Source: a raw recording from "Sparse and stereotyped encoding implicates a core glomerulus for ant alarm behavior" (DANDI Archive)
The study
The authors image odour-evoked calcium responses in the antennal lobe, the brain's first smell centre, of living clonal raider ants (Ooceraea biroi). They ask how alarm pheromones are represented across its glomeruli and how alike this is between individuals. Ants received alarm pheromones, general odorants or paraffin oil (negative control).

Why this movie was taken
It belongs to the general odorant experiment; it was not chosen for what it shows and may be uneventful. A 55-day-old worker (clonal line B; ie1-DsRed, ObirOrco-QF2, 15xQUAS-GCaMP6s) is given 48% 3-hexanone from 2.3 to 7.3 s. GCaMP6s in olfactory sensory neuron axons brightens as calcium rises. Right antennal lobe, two-photon; up is lateral, right is anterior, though the picture may be rotated or mirrored. Left panel: fluorescence, dim planes brightened. Right panel: largest rise over the first two volumes (dF/F) among the planes, black at zero or below; falls are not shown, and movement or depth drift can cause speckle, patches or bright edges. Each frame is a maximum projection of 8 of 33 planes (35-140 µm deep, 15 µm apart), so depth is lost. Sideways movement was corrected; bleaching was not. 40 frames, about 1.2 s apart, 0 to 47.18 s; 0.385 µm per pixel. Contrast is specific to this movie.

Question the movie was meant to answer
Does calcium in the antennal lobe change around the odour pulse and, if so, where, when and for how long?

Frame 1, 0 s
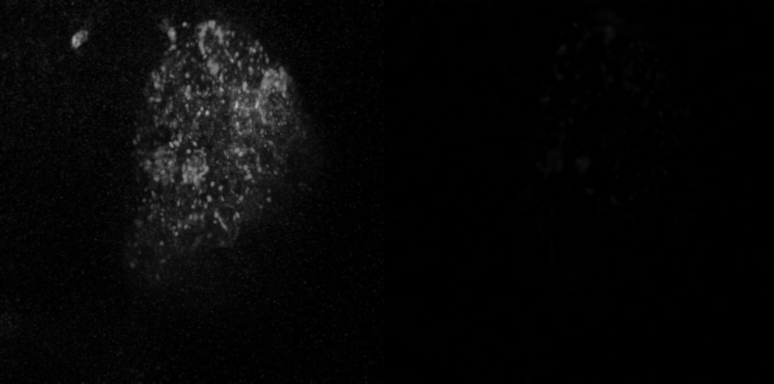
The antennal lobe is at rest, about 2 s before 3-hexanone arrives. In clonal raider ants, olfactory sensory neurons in the antenna carry odorant receptors paired with the co-receptor Orco, which form odour-gated cation channels. The neurons' axons sort by receptor type into roughly 500 glomeruli, where they excite projection neurons and local interneurons. Spikes reaching the axon terminals open voltage-gated calcium channels, and the calcium that enters drives transmitter release. GCaMP6s, driven through Orco, therefore reports the sensory input to each glomerulus, while the lobe's output neurons stay unlabelled.

The axons fill the lobe with bright puncta, probably varicosities or terminal clusters, though some could be indicator aggregates. Denser rounded tufts and rings, including two side by side at mid-lobe, look like single glomeruli. The bright body outside the lobe cannot be identified here.

The dF/F map is almost black, as it must be because this volume is half of its own baseline. The faint patches over the paired tufts are probably spontaneous firing or small shifts between the first two volumes. The pulse will test whether a ketone at high concentration recruits a few glomeruli or many, and how long their calcium stays raised.

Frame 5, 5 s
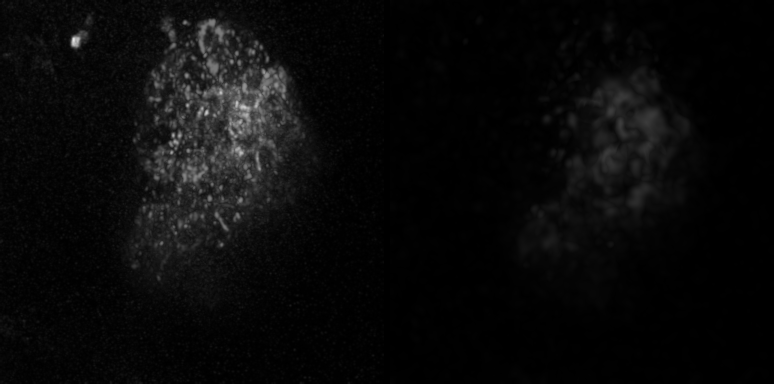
Sensory axons in many glomeruli are now probably loading with calcium as 3-hexanone drives their receptors. The dF/F map stays near its resting flicker until about the onset of the pulse. By 3.6 s one rounded patch near the nominally anterior edge and a weaker one farther medial stand out, and by 4.8 s the rise fills much of the central and anterior lobe, with a fainter patch toward the medial-posterior end. The late jump probably combines odour delivery time, recruitment of less sensitive receptors as concentration builds, and GCaMP6s's slow rise.

The active area breaks into rounded lobes and curved rims, as expected if separate glomeruli respond; in other Hymenoptera, sensory axons often end in the glomerular rim. Much of the lateral and posterior lobe stays dark, so the input is broad but not uniform.

The paired tufts are still recognisable but slightly dimmer and less sharp. The site of the anterior one already rises by about 60% in dF/F, probably from axons at another depth, while the posterior one gains almost nothing. A small depth shift or a real calcium fall could dim them.

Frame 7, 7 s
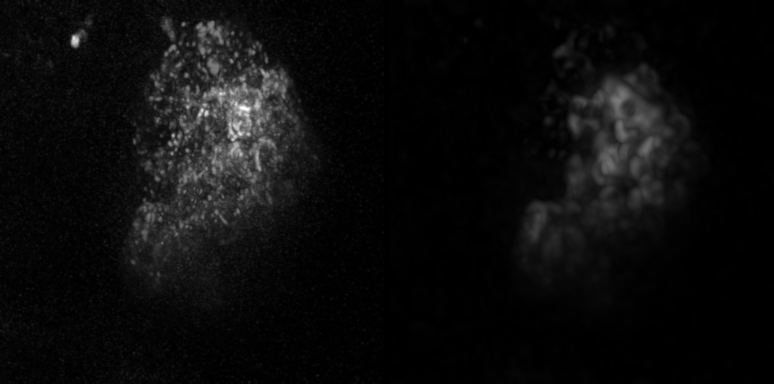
Calcium keeps building in the sensory axons as 3-hexanone continues to flow, with no decline by the end of the pulse. The climb in the central lobe slows as the pulse goes on: dF/F gains about 50 percentage points from 3.6 to 4.8 s, 40 to 6 s and 25 to 7.3 s. The axons may be nearing steady firing, but the smallest gain coincides with a change of fine outlines, and GCaMP6s decays slowly and could hide early receptor adaptation.

The response now resolves into curved bands and rounded lobes, probably individual glomeruli. A round dark spot surrounded by active neuropil could be an unresponsive glomerulus or the core of one with active axons in its rim. The medial-posterior group, faint before, now clearly joins in, while the posterior flank stays mostly dark. The posterior of the paired tufts moves the other way, dimming by about a fifth in raw fluorescence. Odour can silence spontaneously firing sensory neurons in Drosophila (PMC5676773), so its input may be suppressed here, though a depth shift could look the same.

Lateral puncta hold their pattern to 6 s while dF/F climbs, so this part of the rise is mainly calcium rather than a depth shift. By 7.3 s the ring-shaped tuft at the lateral tip and other puncta have changed shape, so the new faint lateral rims could be movement.

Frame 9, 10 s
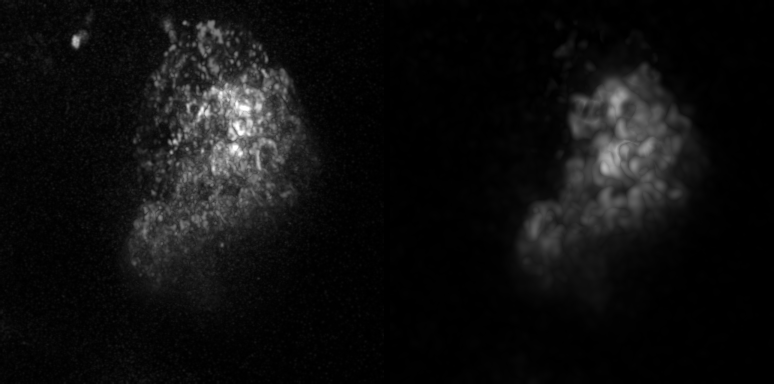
Calcium in the sensory axons keeps climbing after the nominal end of the pulse, through 8.5 s and again by 9.7 s, when central dF/F is about half as high again as at 7.3 s. GCaMP6s lag alone would probably not explain more than 2 s of extra rise. Calcium entry must still exceed removal, so lingering 3-hexanone in the air line or bound on the antenna, or receptors that keep firing after such a strong dose, are likelier. Slow clearance from terminals would let continued input add up, but could not raise calcium by itself.

The central glomeruli lead: a compact cluster there is strongest at 8.5 s, and its neighbours fill in by 9.7 s. Glomeruli between the central lobe and the medial-posterior group now stand out in a nearly continuous band. They have risen roughly in proportion to the centre, so the band probably reflects weaker inputs crossing visibility rather than a later start. The lateral and posterior neuropil still shows little rise, and the posterior of the paired tufts is now about a quarter dimmer than before the odour.

The faint lateral rims stay faint, giving no sign of recruitment there. Lateral and posterior puncta largely keep their pattern between 8.5 and 9.7 s, so the gain in this step is probably mainly calcium.

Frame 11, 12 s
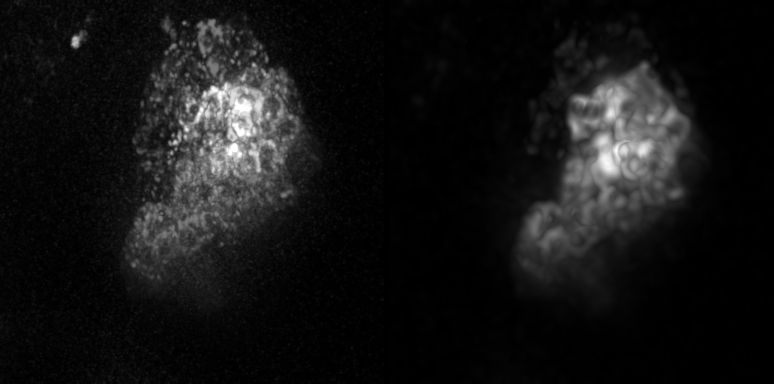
Calcium in the sensory axons is still rising almost 5 s after the nominal end of the pulse, so the input has outlasted the stimulus command by about its own length. GCaMP6s should be dimming by now if firing had stopped, which points to receptors still being driven, probably by 3-hexanone lingering in the air line or antennal cuticle, with slow clearance in the terminals perhaps letting the calcium accumulate.

The same glomeruli lead: average central dF/F climbs from about 210% to 275% by 10.9 s and 330% by 12.1 s, while the compact cluster takes most of its gain in the first of these steps. The central axons also brighten in raw fluorescence. The medial-posterior group strengthens by nearly half, its rounded outlines clearer in both views. The pattern mostly deepens rather than spreads.

Faint speckle starts in the lateral and posterior neuropil at 10.9 s and is clear at 12.1 s. It comes as a step while fine outlines shift, so movement in depth is likelier than recruitment and may inflate the rise. The round dark spot keeps about two thirds of its surroundings' dF/F from 10.9 to 12.1 s, so it brightens with its neighbours rather than joining late.

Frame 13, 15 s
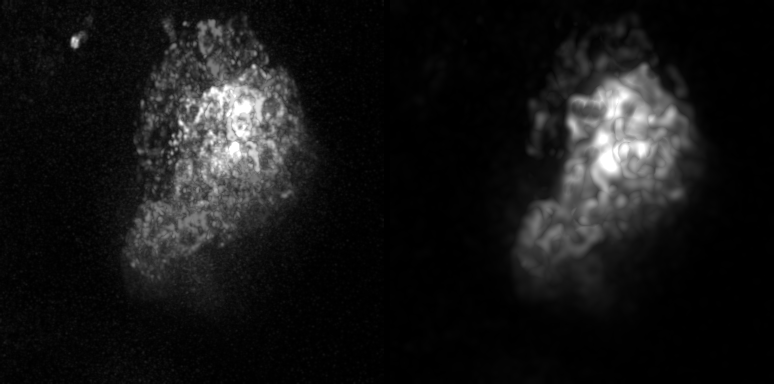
Calcium in the sensory axons of the central glomeruli is still rising about 7 s after the nominal end of the pulse. Mean central dF/F reaches about 400%, roughly a fifth above 12.1 s. The brightest part of the compact cluster has reached the top of the display range, about 680%, so its true height is hidden. A curved band on its medial side has strengthened. The medial-posterior group gains by about the same fraction, mostly by 13.3 s, so input is still growing across the responding glomeruli rather than only where it was strongest.

For calcium to climb this long, entry must still exceed removal, probably because lingering 3-hexanone keeps the receptors firing.

The volumes do not rise smoothly. Two anterior patches brighten sharply at 13.3 s while the compact cluster slips back, and by 14.5 s the cluster jumps up as one patch eases slightly and the other holds. Fine outlines at 14.5 s again resemble those at 12.1 s, so alternating depth shifts probably shape these single steps, with a lasting rise of the patches beneath them. The lateral and posterior speckle grows too, so slow drift may still contribute, and late recruitment there remains unproven.

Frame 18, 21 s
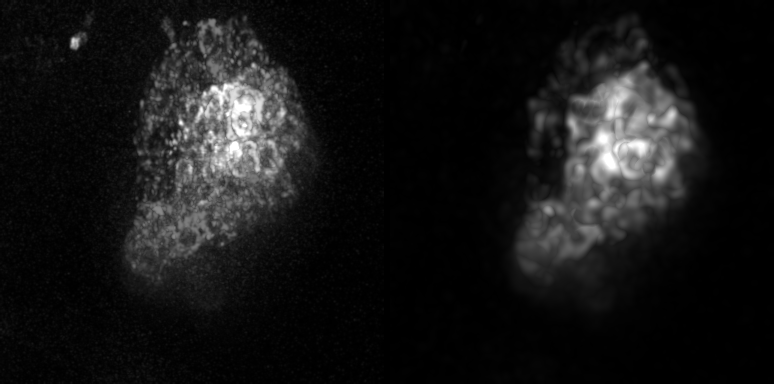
Calcium in the sensory axons has reached its peak and now holds a high, slightly sagging plateau, so entry and removal are nearly balanced. The maximum comes at about 15 to 16 s, some 8 s after the nominal end of the pulse. By 21 s central dF/F has lost only about 7%, and raw fluorescence of the lobe even less.

The small loss is shared: the lateral part of the central response, the rim of a neighbouring ring, probably a glomerulus, and the medial-posterior group all slip by a similar fraction, and the compact core stays near the top of the display range. Many axons are therefore probably still firing, with residual 3-hexanone the likeliest drive. A plateau this flat, lasting longer than the pulse itself, is hard to explain by slow clearance alone, which should give a steady fall.

The curved band medial to the core fades within one volume and flickers afterwards, so its strength at 15 s was probably partly movement. The two anterior patches stay bright. The lateral and posterior patches persist without following the central sag, which favours a lasting depth offset over late recruitment there.

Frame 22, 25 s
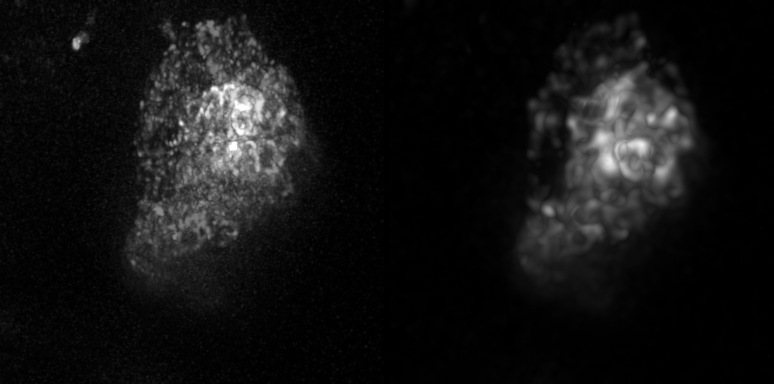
Calcium in the sensory axons has left its plateau and is now falling clearly, 14 to 18 s after the nominal end of the pulse, so removal exceeds entry. Central dF/F drops by about a fifth between 21 and 25 s, and raw fluorescence of the lobe falls with it. The fall is uneven from volume to volume: the centre and the medial-posterior group both dip at 23 s, partly recover at 24 s and drop again at 25 s, so depth movement rides on the real decline.

The compact core dims from its near-saturated level yet remains among the strongest sites. The neighbouring ring, probably one glomerulus, holds the lateral part of its rim better than its surroundings, and two small anterior patches persist. These axons may still receive some drive from residual 3-hexanone, perhaps because their receptors are more sensitive, or they may clear calcium more slowly. GCaMP6s's decay of seconds or less would not by itself sustain a signal this long.

The medial-posterior group has been weakening since 22 s and loses somewhat more than the centre overall, about 30%. The lateral and posterior patches still do not follow the central decline, again favouring a lasting depth offset.

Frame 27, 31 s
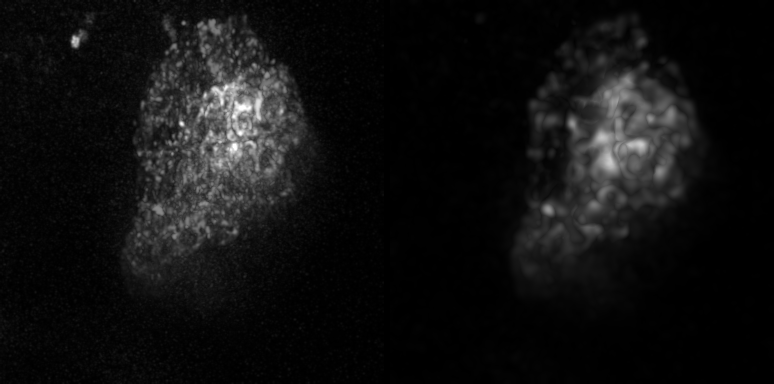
Calcium in the sensory axons is still draining slowly, about 24 s after the nominal end of the pulse, and the central response remains well above baseline. The fall is small between neighbouring volumes but clear across the whole interval. The compact core dims after a brief rebound at 27 s, and the two anterior patches, which had persisted until now, weaken by 31 s. The raw glow of the central axons also drops, although bleaching could contribute.

The neighbouring ring, probably one glomerulus, keeps the lateral part of its rim but loses contrast elsewhere. Its special persistence is therefore less convincing than at 25 s. So long a tail still fits weak firing to residual 3-hexanone, or slow calcium clearance, better than GCaMP6s kinetics alone.

The medial-posterior group partly recovers at 27 s and fluctuates afterwards, so its drop at 25 s was probably mostly a depth shift. The lateral and posterior patches barely change, again pointing to a lasting depth offset.

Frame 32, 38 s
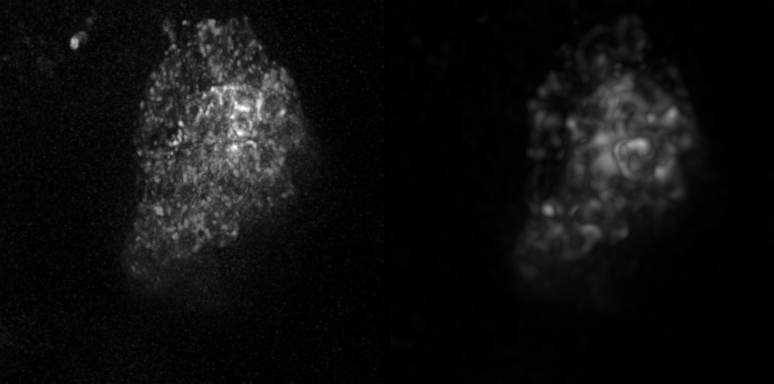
Calcium in the sensory axons keeps draining, now about 30 s after the nominal end of the pulse, and the central response is still above baseline at not quite half its peak. The compact core loses most between 31 and 33 s, when fine outlines also change, so depth movement may add to that step. From there the core and the lateral part of the central response fade only slightly from volume to volume, and the raw glow of the central axons weakens too, partly perhaps through bleaching. The medial-posterior group also dims overall.

The neighbouring ring, probably one glomerulus, now outlasts the core, its rim closed again from 33 s onward. The two anterior patches stand out again, mostly because the core has fallen; only the one at the edge brightens, briefly, at 33 s, so their slow loss since 25 s is probably largely real. These axons may clear calcium slowly or still fire to residual 3-hexanone. However, the posterior-flank patches, which never followed the odour response, persist equally well, so a lasting depth offset could also sustain the ring and anterior patches.

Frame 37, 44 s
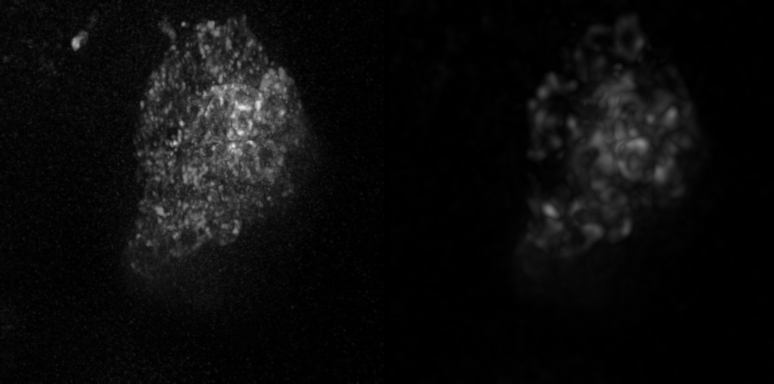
Calcium in the central sensory axons is still draining about 36 s after the nominal end of the pulse, and a residual rise remains. The fall is gradual: the lateral central neuropil and the area beside the ring-shaped glomerulus dim together, and the raw glow there weakens slightly, perhaps partly through bleaching. The slow loss fits vanishing drive from residual 3-hexanone or prolonged calcium clearance.

The ring's rim now fades too, including its brightest lateral part, so its persistence at 38 s was probably a slower decay rather than depth offset alone. The anterior patches also weaken but remain.

In the medial-posterior group, a curved band disappears at 39 s, returns at 40 s and is gone again by 41 s, too erratic for a draining signal and probably depth movement. A compact spot at its posterior edge, over bright puncta, and the posterior-flank patches do not follow the central decline. They now rival much of the centre, so the remaining dF/F increasingly mixes odour response with lasting offset.

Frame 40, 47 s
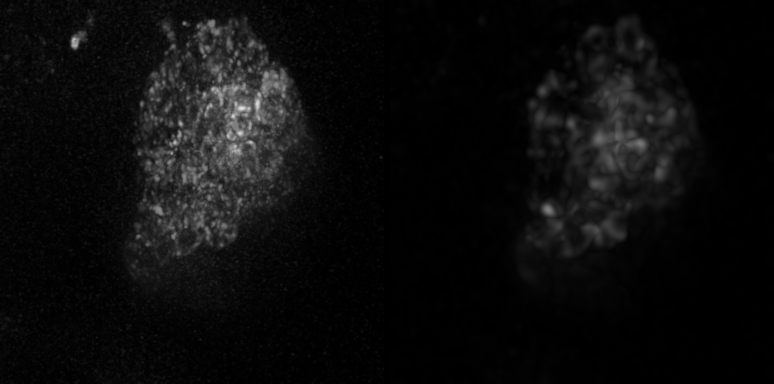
Calcium in the central sensory axons is still well above baseline 40 s after the nominal end of the pulse, and its fall has almost stalled. Central dF/F stays near 120% between 44 and 47 s, nearly a third of its peak, and raw fluorescence of the lobe keeps a similar share of its rise. The ring-shaped glomerulus loses most of its medial rim at 46 s, while the lateral part stays comparatively bright. Puncta in the raw signal change shape at that moment, so this step is probably partly depth movement. The rings at the lateral tip become more distinct, and the posterior-flank patches and the compact spot beside the medial-posterior group persist, again as expected for a lasting offset. The flank's 50 to 60% shows that such an offset could supply part of the central residue, though probably not all of it.

Across the recording, sensory input rose after odour onset mainly in central, anterior and medial-posterior glomeruli, peaked about 8 s after the pulse, held almost level until about 21 s, and decayed over tens of seconds. The posterior of the paired tufts instead dimmed during the odour, by up to a quarter, and regained its brightness by about 27 s, as a suppressed input or a depth shift would. Lingering 3-hexanone and slow calcium clearance both remain possible for the tail. This single trial, without its paraffin oil control, cannot separate them or by itself exclude a solvent contribution.

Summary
Olfactory sensory neurons carry antennal odorant-receptor signals along axons that sort into glomeruli, where calcium entry drives transmitter release. GCaMP6s reports this input, not the lobe's output. Before 3-hexanone the axons were quiet in dF/F. Two patches rose by 3.6 s, and by 4.8 s calcium was climbing through much of the central and anterior lobe and, more faintly, in the medial-posterior group. The rise continued after the nominal end of the pulse, peaked at about 15 to 16 s with central dF/F near 400%, and held almost level until about 21 s. It then drained gradually, reaching half its peak at about 33 s and still nearly a third of it at 47 s. Lingering odour with continued receptor firing probably explains the late climb and plateau, and slow calcium clearance may lengthen the tail. The lateral and posterior neuropil gave no convincing rise, but the posterior of two paired tufts dimmed during the odour. Puncta never fully regained their starting pattern, so a depth offset probably contributes to late dF/F. Bleaching is probably minor: the lobe lost only about 6% of its fluorescence over this ant's ethanol trial.

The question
Yes, calcium changes, and the movie answers the question well for onset and place, less well for the end. There is almost nothing at 0 s, a broad rise by 4.8 s, and strong central, anterior and medial-posterior activity at 10 s. Raw fluorescence of the lobe more than doubles too, so this is not only a dF/F artefact. The response outlasts the pulse by tens of seconds. Its exact end is unclear, because at 47 s residual calcium cannot be fully separated from depth offset. Projection and movement prevent counting glomeruli, while rises at the lateral tip and posterior flank are unproven. Another 3-hexanone trial in the same ant gave much the same map, whereas 48% ethanol gave less than a tenth of the mean dF/F seen here. Air-flow or a shared solvent is therefore unlikely to be the cause, though the paraffin oil trial itself was not seen. Related work found very broad 3-hexanone responses at this dose often in young but not in two-month-old ants (PMC11265976), so this 55-day-old ant responds unusually widely.

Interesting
1. Calcium peaked some 8 s after the pulse, yet in the same ant's other 3-hexanone trial it levelled off by about 6 to 11 s, at about a third of the height, and two other ants peaked at about 10 s. A fixed lag of the air line cannot explain this difference; more vapour from the vial, odour retained on the antenna or longer receptor firing could. The delay is fairly certain, its cause is not. A photoionisation detector at the antenna, electroantennograms and a dilution series would separate delivery, receptor firing and axonal calcium.

2. The posterior of the paired tufts dimmed by about a quarter in raw fluorescence by 10 s and recovered by about 27 s. It fell by about a third in the ant's other 3-hexanone trial, but hardly in the ethanol trial. Odour can suppress spontaneous firing of sensory neurons, as in Drosophila (PMC5676773), so this may be an inhibited input; odour-evoked movement in depth is the alternative. Confidence is low to moderate. Imaging its own plane with a calcium-insensitive axonal marker, and recording single sensilla, would decide.

3. The rim of one ring-shaped structure, probably a glomerulus, outlasted the central core after 33 s. Its axons may fire longer, receive less presynaptic inhibition or clear calcium more slowly. Confidence is low, because depth movement reshaped the ring. Repeated trials with a calcium-insensitive axonal marker would check movement, and blocking GABA receptors would test inhibition.

